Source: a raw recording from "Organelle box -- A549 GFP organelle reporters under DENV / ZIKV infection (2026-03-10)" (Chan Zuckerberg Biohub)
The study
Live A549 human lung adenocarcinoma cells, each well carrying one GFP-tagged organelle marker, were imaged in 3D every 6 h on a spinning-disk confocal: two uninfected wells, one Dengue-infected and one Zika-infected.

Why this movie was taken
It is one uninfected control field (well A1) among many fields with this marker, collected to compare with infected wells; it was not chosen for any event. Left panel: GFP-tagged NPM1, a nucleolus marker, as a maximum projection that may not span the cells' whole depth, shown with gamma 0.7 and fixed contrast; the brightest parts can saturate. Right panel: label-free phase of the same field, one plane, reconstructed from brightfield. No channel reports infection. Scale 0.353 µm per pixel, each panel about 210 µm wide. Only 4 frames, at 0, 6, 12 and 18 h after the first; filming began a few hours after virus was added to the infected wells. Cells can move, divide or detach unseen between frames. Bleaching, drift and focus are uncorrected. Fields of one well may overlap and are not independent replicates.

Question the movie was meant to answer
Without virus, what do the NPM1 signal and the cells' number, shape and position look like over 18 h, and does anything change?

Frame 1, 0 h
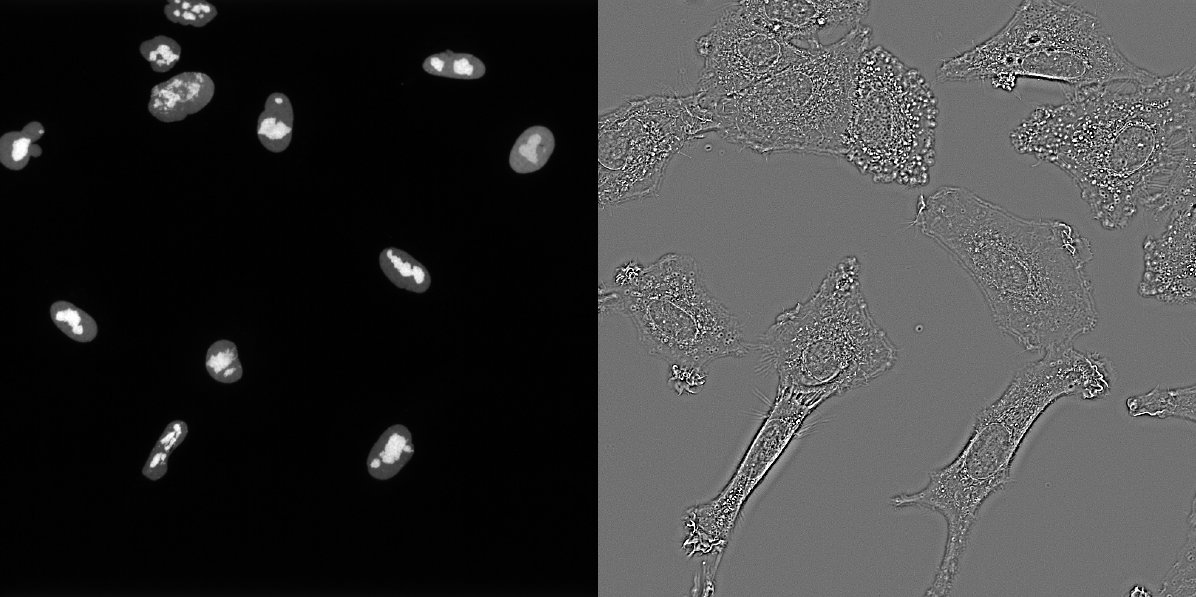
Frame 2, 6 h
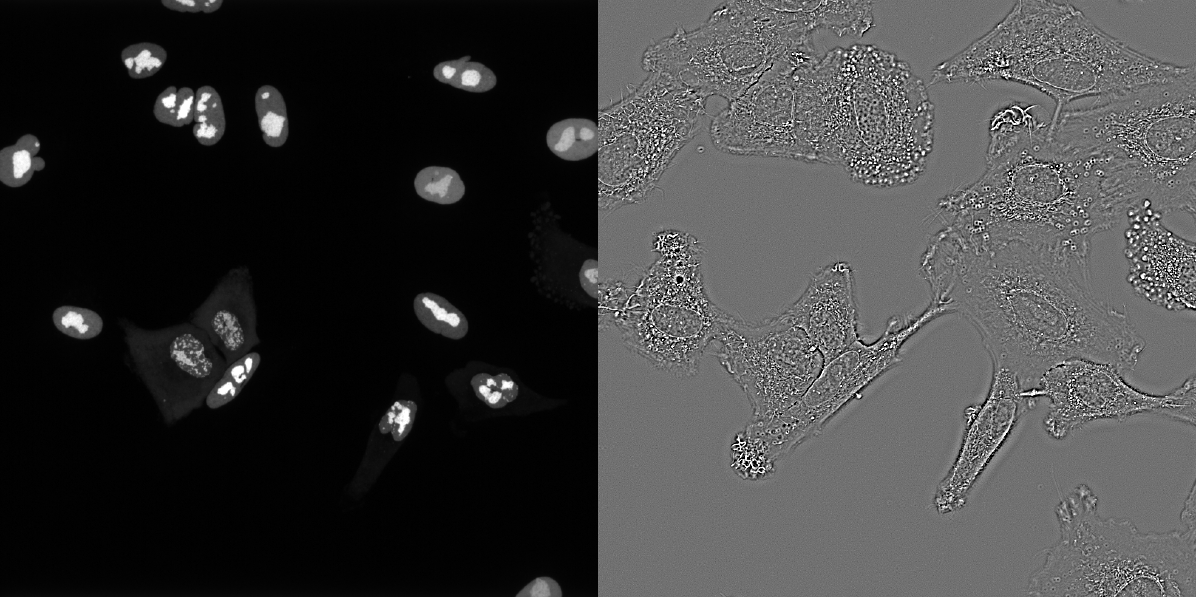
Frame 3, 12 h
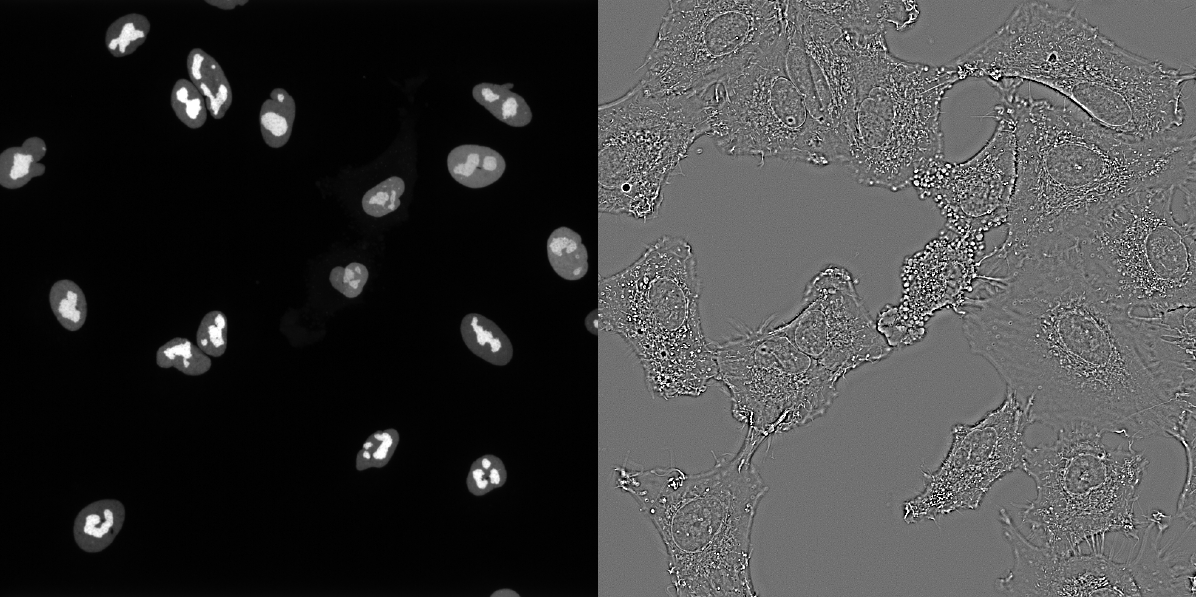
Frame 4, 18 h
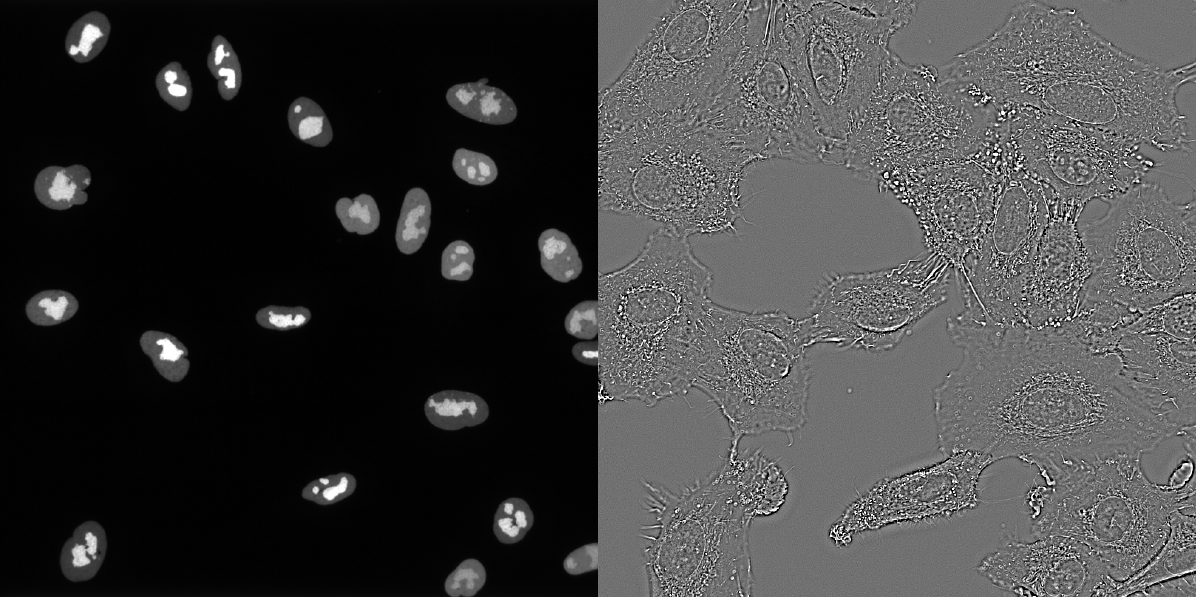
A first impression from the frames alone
Two discrete NPM1 partition classes, apparently passed from mother to daughters. Frames: a subset of nuclei has grey nucleoli only about twice as bright as a raised nucleoplasm, while neighbours under the same conditions show strong contrast. No tracked nucleus clearly switches class. At 12 h two probable daughters, and at 18 h two more, share the ratio of their likely mothers. Known: NPM1 partition depends on oligomerisation, phosphorylation and binding to rRNA and nucleolar proteins, and mitosis largely dissolves and rebuilds the nucleolus. Inference: a ratio that returns after rebuilding points to a stable cell property (expression of a partner, ploidy, tagged-to-untagged ratio, or a subclone in the line) rather than passing stress. The lineage links rest on 6 h gaps.

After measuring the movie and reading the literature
Two stable NPM1 patterns in one cell line
Cells of this NPM1-GFP line fall into two separate kinds, with GFP either packed into the nucleolus or spread more evenly through the nucleus; no uninfected cell cleanly followed between divisions changed kind (0 of 95 frame-to-frame links) and the few daughters followed matched, but why is untested.

First, what could not be tested: tag genotype, untagged NPM1, 3D ratios and links finer than 6 h. The cause of this pattern is therefore inference throughout.

NPM1 is the main protein of the nucleolus's outer layer. In this uninfected field some nuclei hold NPM1-GFP tightly in the nucleolus while neighbours have grey nucleoli in a bright nucleoplasm. Measurement confirms two classes. In four uninfected fields the ratio is narrow around 2.0 or broad around 4.7, with 2 of 188 nucleus-frames between 2.4 and 2.8. Unimodality is rejected with one value per track, and the gap survives without outlining nucleoli. All five other movies opened contain both classes, in uninfected and infected wells, though one field has a single low reading in 37.

Between divisions the class is stable in uninfected wells: 0 of 95 clean links change, against 27 expected when partners are scrambled. In infected wells 3 of 48 change; two are linking errors and one is real, a swelling ZIKV-well nucleus whose nucleoli dissolve, as before division or from damage.

Passing from mother to daughters is less secure. Six of six uninfected sister pairs agree, but only three pairs are linked by program on both sides, and a mother is seen in only two. Chance alone gives this about 5% of the time. High-class newborns also read low briefly (2.05, then 5.47), so the 12 h newborns named by the first reader (2.42, 2.68) prove nothing at 12 h; their 18 h state, low under any plausible link, does the work. I rate inheritance as likely over one division, and untested beyond it.

I favour a mixed tagged line in which low cells carry an altered fusion or a different allele mix (about 60%). Low cells keep a fixed nucleolar-to-nucleoplasmic proportion in all five movies where it could be fitted, like a passive client. Edited pools hold varied alleles, and NPM1 R2 is nucleoplasmic. Against this, the record gives no line history, high cells are decoupled in only some movies, and low cells differ somewhat in nuclear area, mean intensity and nucleolar share, which a biological rival would also predict; area and total lose significance with one frame per cell in uninfected wells.

The maximum projection makes absolute ratios unreliable but does not readily produce a gap that follows each cell for 18 h beside neighbours of the other class. Sequencing cloned cells of each class, and staining NPM1 in untagged parental A549, would decide. No print report was found in ten searches. The practical message is that NPM1 release in this line should be compared within class.

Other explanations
1) Heritable biological difference in A549 cells changing native NPM1 partition, tag normal: about 28%. For: low cells differ beyond GFP placement. Uninfected nucleus-frames: area 1580 vs 1400 px (p=0.0008), mean intensity 74 vs 86 (p=4e-8), nucleolar share of area 0.21 vs 0.26 (p=1e-10), phase contrast of nucleolus 3.8 vs 6.3 (p=0.003); infected: total 97k vs 127k (p=0.007) and area smaller, not larger. These p-values count repeat frames as independent; with frame 1 only, uninfected area (p=0.18) and total (p=0.4) do not differ, infected do (p=0.047, 0.011). The area and phase differences reverse or vanish in infected wells, so they are weak. Phosphomimetic NPM1 partitions less.
2) Tag dosage with total NPM1 above nucleolar capacity: about 6%. Against: GFP total is not higher in low cells and nucleolar GFP is lower. Untagged NPM1 unknown.
3) Passing stress or cell-cycle state: about 3%. Mitosis does move R across the cut briefly; but low cells without cytoplasmic GFP stay low up to 18 h.
4) Projection, focus, display: about 3%. A maximum projection lacking part of the depth could lower R in single nuclei and makes absolute R and 'share of signal' unreliable. It does not easily give a gap that stays with each cell over 18 h while neighbours in the same frame differ, nor a brighter nucleoplasm. Gamma keeps order, saturation narrows the gap, no averaging is involved. Only the 3D stacks can close this.
5) Virus as the cause: not needed, since both uninfected wells show both classes.

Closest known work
Nearest, PMC5707013 (opened, passages): eGFP-NPM1 R2 lacking exons 11-12 is nucleoplasmic in HEK293, wild type nucleolar. Same: shift to nucleoplasm. Differs: transfected; nothing on two classes or inheritance. Left as new: two discrete classes, stable over 18 h, inside one NPM1-GFP line.
PMC11037917 (opened, passages): split-mNeonGreen edited cells have diverse genotypes and need cloning. Differs: iPSCs, no partition classes.
PMC12075812 (opened, passages): imprecise integration is common. Differs: no NPM1.
PMC5383266 (opened, passages): mutant NPM1 location depends on its ratio to wild type. Differs: AML mutants, cytoplasmic.
PMC5827731 (opened, passages): truncations alter droplet partition; phosphomimetics partition less.
PMC3902904 (abstract only): B23.3 is retained less in nucleoli than B23.1.

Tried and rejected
Gap from saturation, gamma or segmentation: rejected. Uninfected switching: one hit, an edge-cut linking error. The link test can see change: scrambled partners give 27 of 95, and it caught the real ZIKV change. Three components: worse BIC. Clonal patches: same-class nearest neighbours exceed chance in only 2 of 12 field-times (main 18 h p=0.011, DENV_3 0 h p=0.002), no correction; not shown. Nucleolar structure from phase: crops too noisy. Dropped from my first draft: the 6 h pair 5.86/6.63 (sisterhood doubtful), equal total GFP as a general claim, and decoupling in high cells as a general claim. Left unclassified: other newborn pairs lacking two later readings.

